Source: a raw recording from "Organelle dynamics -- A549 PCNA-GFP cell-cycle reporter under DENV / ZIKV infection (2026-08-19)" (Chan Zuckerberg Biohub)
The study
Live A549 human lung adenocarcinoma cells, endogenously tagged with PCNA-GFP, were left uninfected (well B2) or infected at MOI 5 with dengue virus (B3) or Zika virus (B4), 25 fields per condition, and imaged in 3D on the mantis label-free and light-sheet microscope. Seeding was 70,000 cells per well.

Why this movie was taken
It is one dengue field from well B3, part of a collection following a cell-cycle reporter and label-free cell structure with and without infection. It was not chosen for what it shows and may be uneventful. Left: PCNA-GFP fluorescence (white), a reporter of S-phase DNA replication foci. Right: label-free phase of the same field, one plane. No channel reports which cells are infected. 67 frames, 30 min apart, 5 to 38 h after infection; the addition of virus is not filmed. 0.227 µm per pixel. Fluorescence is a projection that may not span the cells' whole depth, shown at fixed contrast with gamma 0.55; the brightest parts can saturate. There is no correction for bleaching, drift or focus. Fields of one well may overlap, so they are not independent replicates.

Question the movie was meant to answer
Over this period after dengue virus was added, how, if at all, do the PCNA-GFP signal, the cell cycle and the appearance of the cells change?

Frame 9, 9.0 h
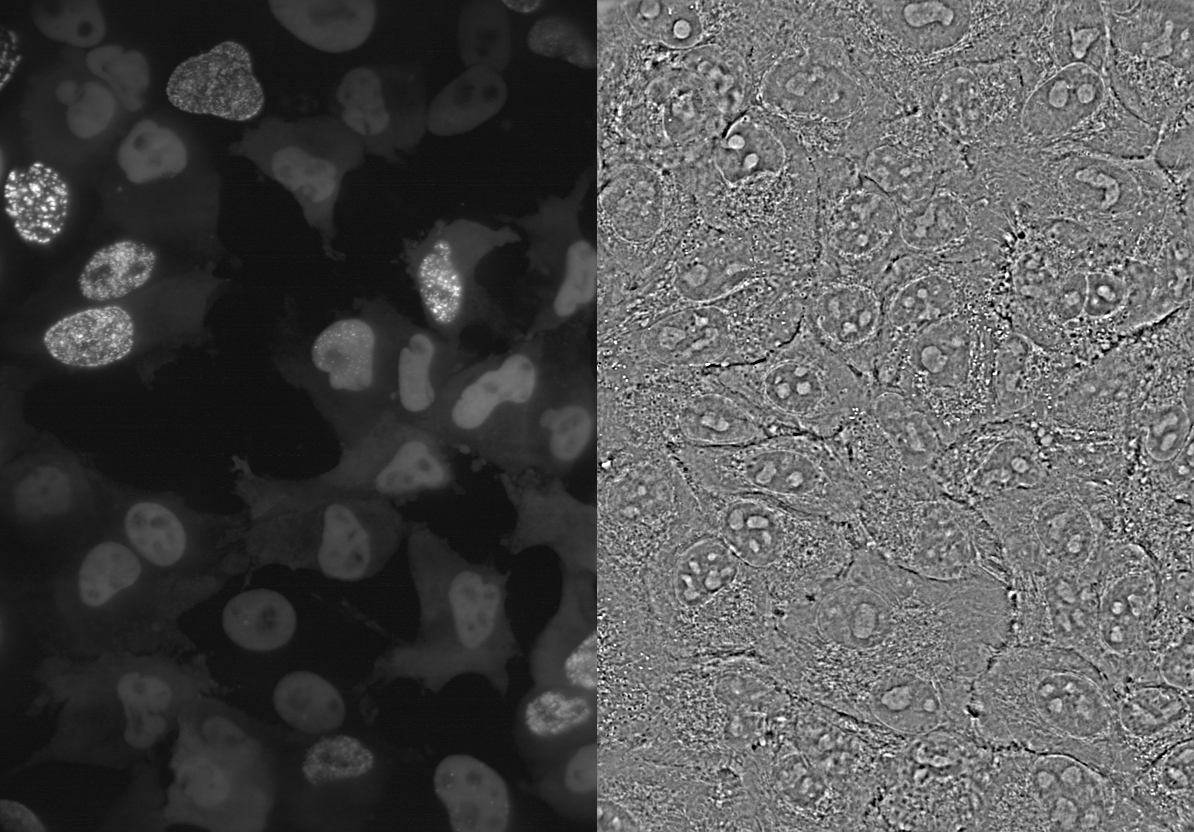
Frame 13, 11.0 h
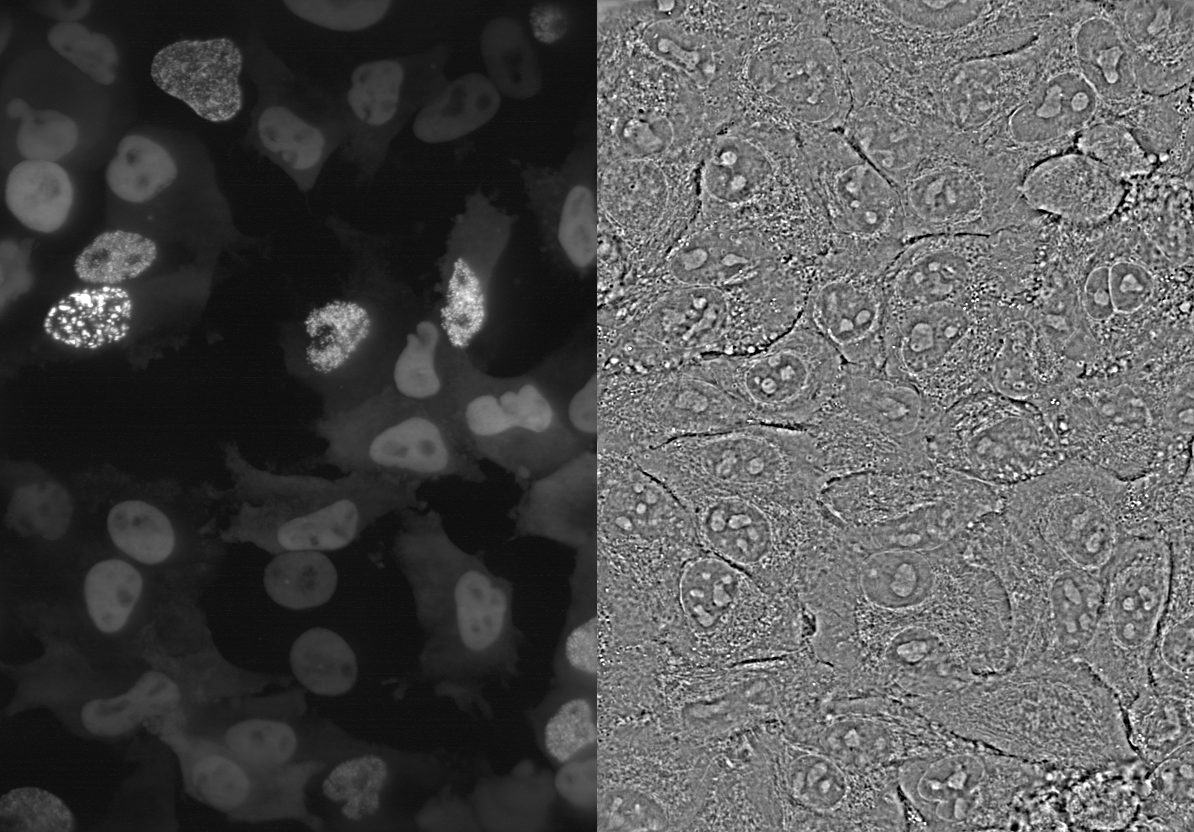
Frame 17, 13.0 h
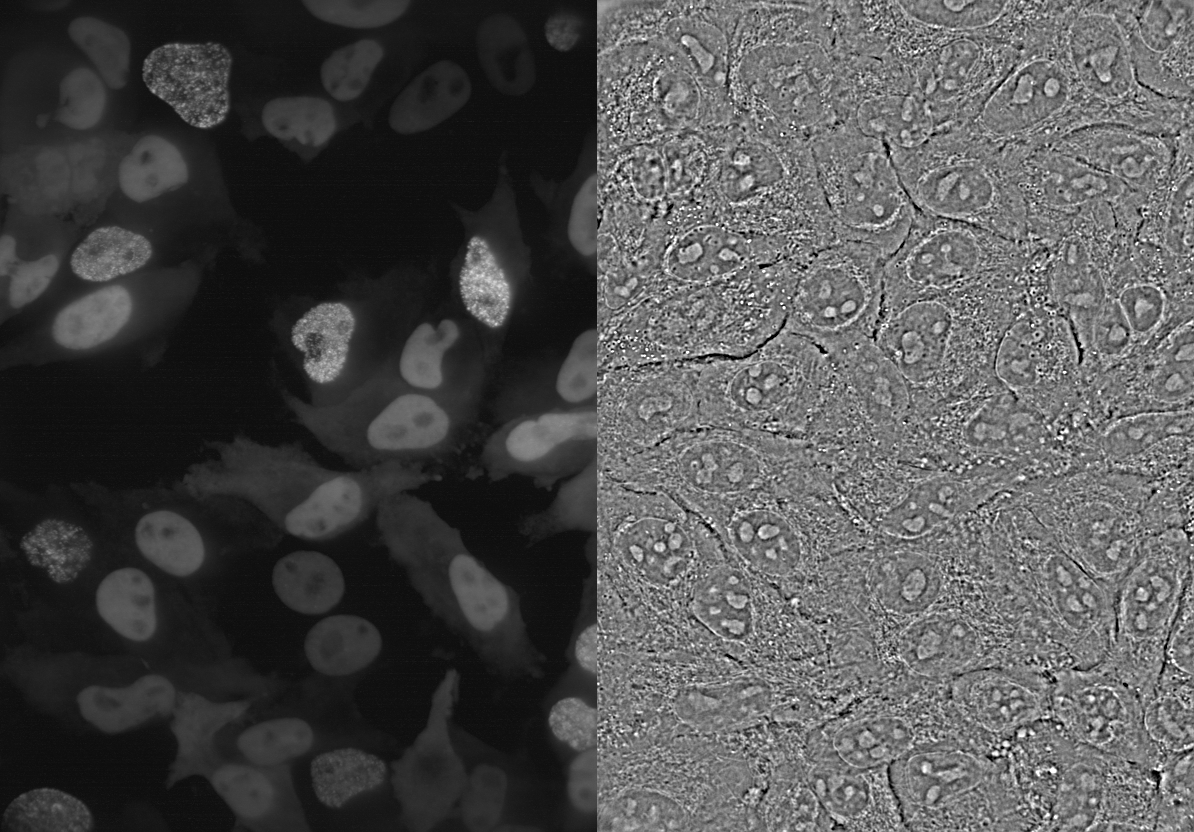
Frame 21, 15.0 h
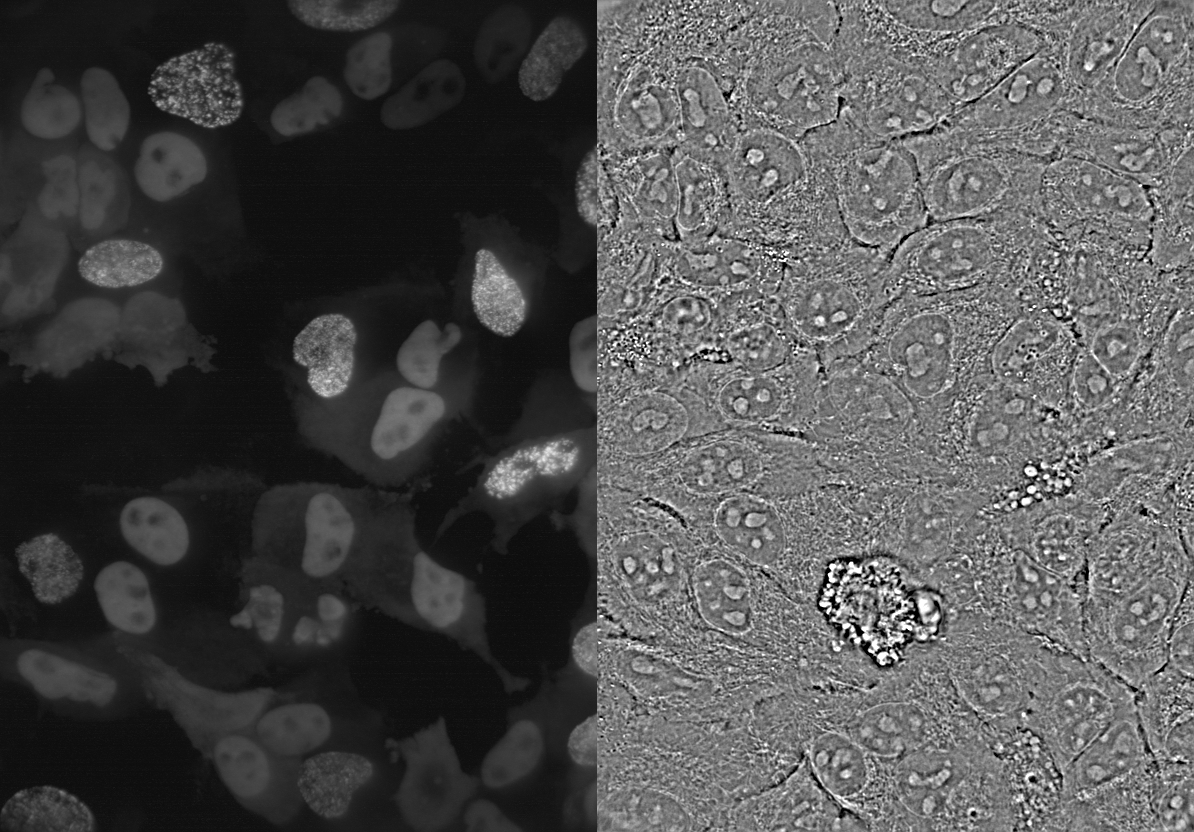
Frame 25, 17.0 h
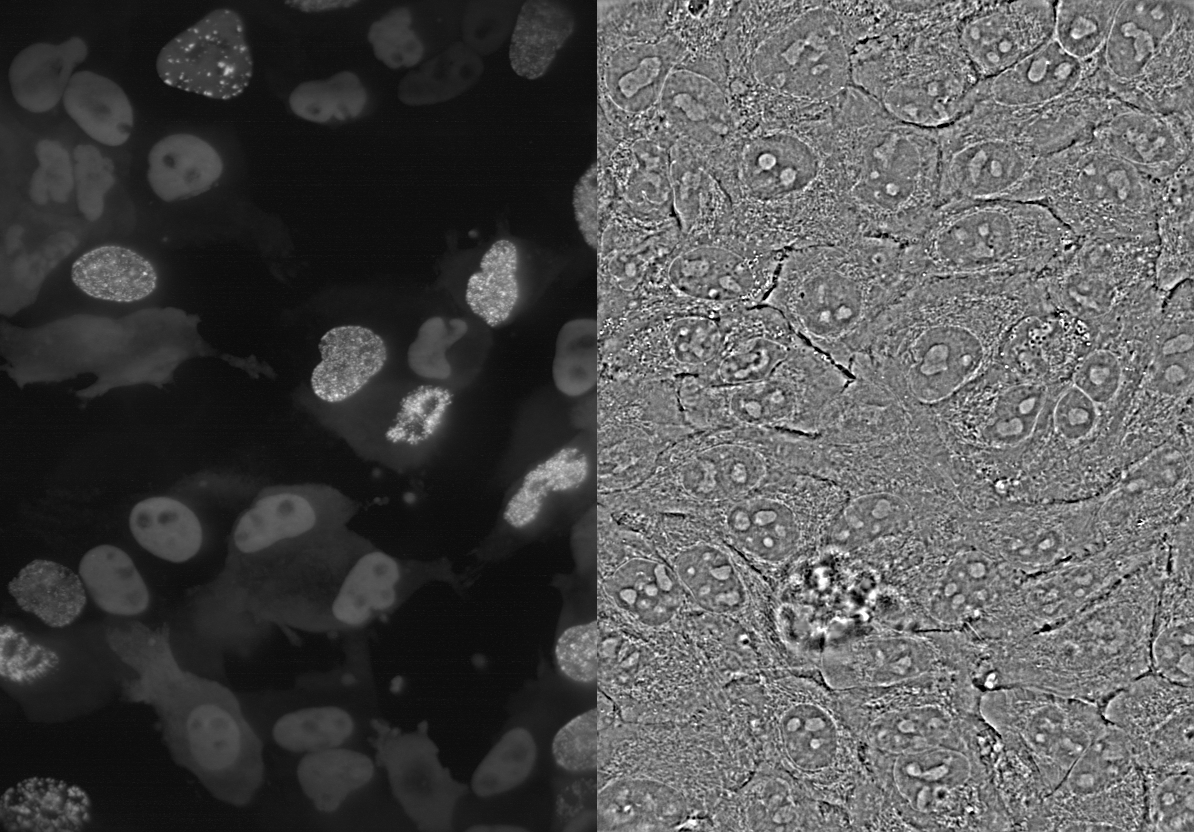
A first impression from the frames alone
S phase ends without late PCNA clusters in four nuclei, and all four cells die undivided. Seen: foci appear at about 9, 13.5, 16 and 18.5 h and fade at 20, 25, 26.5 and 27 h. The fine pattern goes to near-smooth without the few large clusters that precede normal S-phase exit. All four cells collapse 1.5-11 h later with no mitosis. Dividing cells in the same field whose S-phase end is clear do form clusters, as did the uninfected nuclei compared in the summary (about 14-19 h). Established: PCNA normally stays loaded through the late-replicating heterochromatin stage. Inference: the cells may unload PCNA or stop firing late origins before the genome is copied, as a step toward death. That would be a replication-abort state and not a classical arrest. Focus or depth could hide clusters in one nucleus, but hardly in four, while the nearby upper-right nucleus shows them clearly.

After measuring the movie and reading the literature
Some dengue-exposed nuclei lose replication spots mid-S phase
In one well of cells given dengue virus, nine nuclei across three filmed fields lost the spots that mark DNA copying without first showing the large late spots seen in 11 of 12 uninfected nuclei; the four followed closely died undivided, but whether the virus caused this, and whether copying was really unfinished, was not tested.

The tests that would prove an aborted S phase could not be run: DNA content or EdU, an infection marker, the full z-stacks, blind scoring and a second well are all missing. A rough unblinded Fisher test of clustered against unclustered exits was not significant (p = 0.13).

What is seen is clear. In normal S phase, PCNA foci end as a few large clusters marking late-replicating DNA, then the nucleus turns smooth. Of 12 uninfected exits, 11 showed this: contrast climbed to 0.33-0.55 and fell within one to three frames. One faded slowly without clusters (0007 id 114). Four nuclei in the main dengue field formed clusters too, and one then entered mitosis.

The four named nuclei did not. Foci appeared at frames 10, 23-24, 28 and 18, kept a mid-S texture, and vanished at about frames 31, 44, 45 and 41 with no late rise. Three changed within one or two frames; the heart-shaped one faded over hours. While the peanut nucleus was smooth, its neighbour was punctate in the same frame, which argues strongly against focus. The archive's projection may omit some depth, so hidden clusters are unlikely but not excluded; no averaging was applied by me. All four cells collapsed 1.5-11.5 h later, undivided.

Five further nuclei in two other dengue fields looked the same, making nine in 3 of 3 dengue fields, which may overlap and share one well. The Zika field had ten clustered exits and three weak late fades; one low-scoring track was not inspected.

My reading is that replication stopped early in these nine nuclei (about 55%). That DNA was left uncopied is inferred. So is a role for dengue, because infection is not reported, the control wells are sparser, and one uninfected nucleus also skipped clusters. The shorter focal phase (8.5-11.5 h) overlaps clustered Zika nuclei. A link to death is not established: many cells die, one intermediate 0078 nucleus stayed intact for 14 h or more, and clustered nuclei also sometimes stayed undivided.

There is no source paper. The nearest work opened is PMC11765805, where hydroxyurea dissolves PCNA foci within minutes and leaves residual dots. Zika damages DNA and drives faulty mitosis in neural progenitors (PMC9093132); dengue activates RNase L in A549 (PMC8177694), an untested route. What is left as new is drug-free mid-S focus loss in a dengue-exposed culture. Nine searches of open titles and abstracts did not find it.

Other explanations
1. Replication continues to completion with late foci too weak, fine or deep to see (about 15%). For: one projection, no DNA readout. Against: the same imaging shows late clusters in neighbours and controls, including at later frames.
2. Normal or cell-line variation (about 15%). For: 1 of 12 uninfected exits lacks clusters (id 114), and the rough Fisher test is not significant. Against: id 114 is slow, over about 8 h; no abrupt case was seen in 12.
3. Early pre-death nuclear change erasing foci (about 10%). For: lower and right cells die within about 2.5 h. Against: heart and peanut stay intact for 8-11 h.
4. Focus, depth or projection artefact (about 5%). Against: crisp edges and a punctate neighbour in the same frame. The raw stacks were not available.
As to trigger, separate from the above: crowding, debris from dying neighbours, light damage or a well effect instead of virus in that cell. For: one well per condition, control wells sparser. Against, weakly: the dense Zika field with deaths had 10 clustered exits and no abrupt mid-S loss among the tracks inspected.

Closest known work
Nearest opened: PMC11765805 (selected passages): live PCNA/RPA1 imaging; hydroxyurea dissolves PCNA foci within about 5 min, released PCNA joins the diffuse pool, residual PCNA stays in the largest foci. Same: abrupt focus loss in S phase with leftover dots. Differs: drug, reversible, no virus. Left as new: mid-S focus loss without a drug, in a dengue-exposed culture, in 9 nuclei.
PMC9093132 (opened, selected passages): Zika in neural progenitors causes DNA damage, no Chk1/Chk2 activation, unscheduled mitotic entry and mitotic catastrophe. Same: flavivirus disturbs the cell cycle. Differs: virus and cell type; the four cells here show no mitosis; passages read show no live PCNA.
PMC8177694 (opened, selected passages): dengue activates RNase L in most infected A549 cells, unevenly between cells. Possible mechanism only; passages read do not treat S phase.
PMC3447815 (abstract only): early, mid and late S-phase PCNA patterns.
PMC3966871 (abstract only): dengue A549 proteomics; no PCNA foci in the opening read.
PMC7349641 (abstract only): p21 acts on PCNA in S phase.

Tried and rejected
- Fisher test on rough, hand-entered, unblinded counts: p = 0.13. It does not support a frequency difference.
- Rule (late peak at least 0.28, intact afterwards): dengue 16 tracks clustered, 25 not; control 11 and 0; Zika 10 and 4. It missed control id 114, which was added by eye (11 of 12), and the right neighbour. Nine of the 25 dengue entries are eight of my nine nuclei (peanut twice); the other 16 are edge or broken tracks, fades soon after onset, or residual-dot fades, so the rule is not a rate.
- 0078 id 33 passes the rule (0.284) but looks intermediate. 0023 id 14 exits early (fr 18) with sparse dots and could be a late-S nucleus. Zika id 26 was not inspected.
- Zika ids 24 and 41 hold sparse dots for hours and 126 dies while still punctate; these were left unclassified.
- Nucleoplasmic PCNA before and after loss: about unchanged or slightly up in lower and peanut, down in heart; does not separate unloading from protein loss.
- Nuclear area was not usable as a DNA proxy.
- S-phase length rejected as proof because clustered Zika nuclei are as short.
- First tracking run gave no output; rerun in a check. Right neighbour and peanut tracks broke, so were re-segmented.

